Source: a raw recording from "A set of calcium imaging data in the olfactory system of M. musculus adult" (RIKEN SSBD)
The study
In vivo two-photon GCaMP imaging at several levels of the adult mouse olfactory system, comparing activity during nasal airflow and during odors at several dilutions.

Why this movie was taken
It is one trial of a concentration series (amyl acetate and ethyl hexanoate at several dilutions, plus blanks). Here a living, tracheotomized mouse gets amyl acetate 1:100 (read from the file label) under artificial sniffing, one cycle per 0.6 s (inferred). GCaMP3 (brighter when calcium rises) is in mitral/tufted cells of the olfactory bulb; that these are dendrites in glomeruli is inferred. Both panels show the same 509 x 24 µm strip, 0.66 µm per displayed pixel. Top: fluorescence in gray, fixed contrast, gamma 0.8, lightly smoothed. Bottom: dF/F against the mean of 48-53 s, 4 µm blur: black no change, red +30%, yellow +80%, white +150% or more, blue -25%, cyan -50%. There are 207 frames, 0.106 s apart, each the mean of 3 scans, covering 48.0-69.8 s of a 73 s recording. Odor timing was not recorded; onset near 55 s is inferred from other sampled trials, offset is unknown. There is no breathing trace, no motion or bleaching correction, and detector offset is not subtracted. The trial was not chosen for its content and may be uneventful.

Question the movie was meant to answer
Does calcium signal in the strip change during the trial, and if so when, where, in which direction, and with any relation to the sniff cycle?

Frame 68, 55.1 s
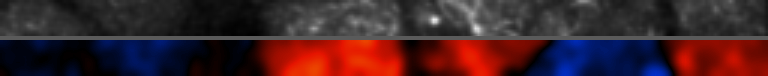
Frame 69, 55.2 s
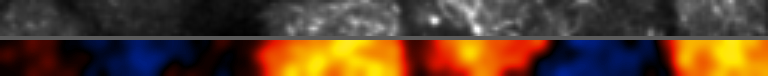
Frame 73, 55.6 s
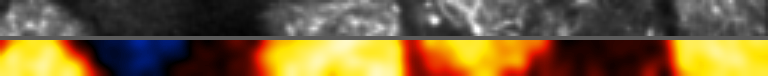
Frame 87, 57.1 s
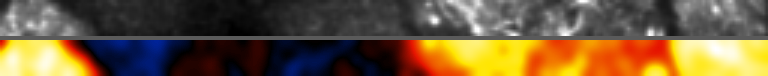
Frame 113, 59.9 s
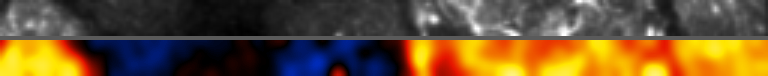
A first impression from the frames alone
Delayed, stepwise response that outlasts odor clearing and shifts its place in the sniff. Seen: this territory stays slightly low while both flanking glomeruli jump at 55.1-55.2 s, climbs over later sniffs, is brightest near 62.2 s as the outer glomeruli shut off, and is still clearly raised and sniff-paced at 69.8 s. The notes measured a changed peak phase relative to its neighbour. Indicator decay cannot give a rise at odor end. Inference: weak receptor drive integrated by recurrent tuft excitation, released inhibition, an odor metabolite made in the nose, or retained odor.

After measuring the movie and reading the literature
Late-starting glomerulus keeps pulsing after odor, half-cycle off
In both amyl acetate trials from one mouse, a patch of the olfactory bulb responded slowly, brightened again when the odor appeared to stop, and for about 8 seconds afterwards pulsed with the artificial sniff about half a cycle away from its pre-odor timing.

In 2 of 2 amyl acetate trials from one mouse, the patch between the two right-hand responders did what the first reader described. The cause is untested: there is no odor sensor, receptor-input imaging or pharmacology.

At 1:100 the right glomerulus is up 139% on average in the first sniff, this patch 4%. It climbs sniff by sniff to about 100% by 59 s. The dip at 55.1 s is an ordinary sniff trough. It then begins to fall, and rises again by 25 points as the left glomerulus shuts off between 61 and 62 s (22 points at 1:300). Against this, ethyl hexanoate trials show 8-11 points at the same time, and the early climb contains equally large changes; so the step is real but partly generic.

Timing is the strongest part. Measured against a quiet region of the same movie, the patch's pulse sits 291 and 292 ms from its pre-odor phase in the 0.6 s cycle, in 12 of 12 two-sniff windows, against 2, -18 and -15 ms in the blank and two ethyl hexanoate trials. It is not unique: the left neighbour and right glomerulus also keep shifted phases, each different.

Could processing have made it? Each frame averages three scans, giving about 5.7 samples per sniff; that is enough for the phase of the basic rhythm, not for waveform detail. The same processing gives no shift in 3 of 3 other trials. Gamma was inverted, and detector offset does not change phase. Lateral motion is tiny. Structure correlation fell to 0.82 at 1:100, and z-shift cannot be measured, though sharp borders and opposite neighbour behaviour oppose it. The excerpt ends before the 1:100 response does.

Why does it last? The left neighbour reached similar peaks to both odors but stayed raised only after amyl acetate, though ethyl hexanoate was more dilute. Persistence was longer at the higher dose. I favour slowly clearing ligand driving this patch late in each sniff, plus release from inhibition, at about 45%. Against it: another amyl acetate glomerulus stops at once, dose delays differ between territories, and the rise is no slower at 1:300. Circuit persistence and a nasal metabolite remain.

The nearest paper opened, PMC13684750, reports delayed, out-of-phase responses to esters through nasal metabolism; PMC8059884 reports slow rises and slow returns. What I did not find in print is the half-cycle displacement after odor. The likely source paper and two persistence papers could not be read. This is a well-measured new case of a known kind.

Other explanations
1) Circuit-generated persistent discharge or afterimage, about 27%. For: outlasts odor, dose-dependent. Against: the neighbour, driven to a similar peak by ethyl hexanoate, shows none. Untested: needs receptor blockade after offset.
2) Nasal metabolite as the specific ligand, about 16%; overlaps the best account. For: delayed, out-of-phase responses are printed for esters; left glomerulus stops while this one continues. Against: that work finds weak sniff modulation, whereas here modulation at 1:100 is 0.21 on a mean of about 0.9; the odor-end step is not predicted. Untested: needs the metabolite and an enzyme inhibitor.
3) Release from inhibition alone, about 6%. For: step at odor end. Against: response is already near 1.0 during odor at 1:100, and the phase shift builds before odor end.
4) Delivery residue or valve/flow change, about 5%. For: slow territory rises up to +0.17 and right up to +0.22 in the blank's odor window; small offset bumps with ethyl hexanoate. Against: no lasting rise or phase shift there (0 of 3). Odor residue in tubing cannot be excluded without a sensor.
5) Motion, z-shift, decay or bleed-through, about 1%. Against: decay cannot rise at odor end; neighbours fall while this rises; sharp borders; tiny lateral motion. z-shift itself was not measurable.

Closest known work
NEAREST OPENED: PMC13684750 preprint (passages): esters drive acid-sensitive glomeruli through nasal metabolism, with delayed onset and sniff-averaged M/T signals 'out-of-phase'. Same: ester, delay, phase. Differs: weak sniff modulation; phase compared between odors, not with the pre-odor rhythm; post-odor persistence not in passages read.
PMC8059884 (passages): glutamate onto M/T tufts shows slow 'facilitating' rises, prolonged increases returning slowly after offset, and slowly increasing responses recruited in weakly responsive glomeruli at higher concentration. Same: slow rise, slow return. Differs: no post-odor phase shift or odor-end step in passages read.
LEFT AS NEW: the half-cycle displacement of sniff-paced activity after odor, with the odor-end step, in 2 trials.
Not readable: PMC3761593, Patterson 2013 'odor afterimage', and Matsumoto 2009 'Odor-induced persistent discharge of mitral cells' (title); these could already contain it.
PMC7378796 (passages): sniff-locking of M/T signals. PMC3610170, PMC4672005 (passages): sniff-bound dynamics, concentration latency; offset signals can reflect sniff bursts, which the fixed artificial sniff avoids here.

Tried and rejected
Initial suppression: the dip at 55.1 s is the normal sniff trough.
Motion and sniff-locked motion: too small.
Sniff-pump timing change or wrong assumed period: a quiet-region reference removes the 15-40 ms drift and leaves 291-292 ms.
Detector offset: phase unchanged.
Indicator decay: excluded by the rise at odor end and by the neighbour's fast fall after ethyl hexanoate.
One shared exponential washout: dose delays differ; weak, two trials.
Step size as unique: rejected, the early climb gives larger values of the same statistic.
Uniqueness of the territory: rejected, two other territories keep shifted phases.

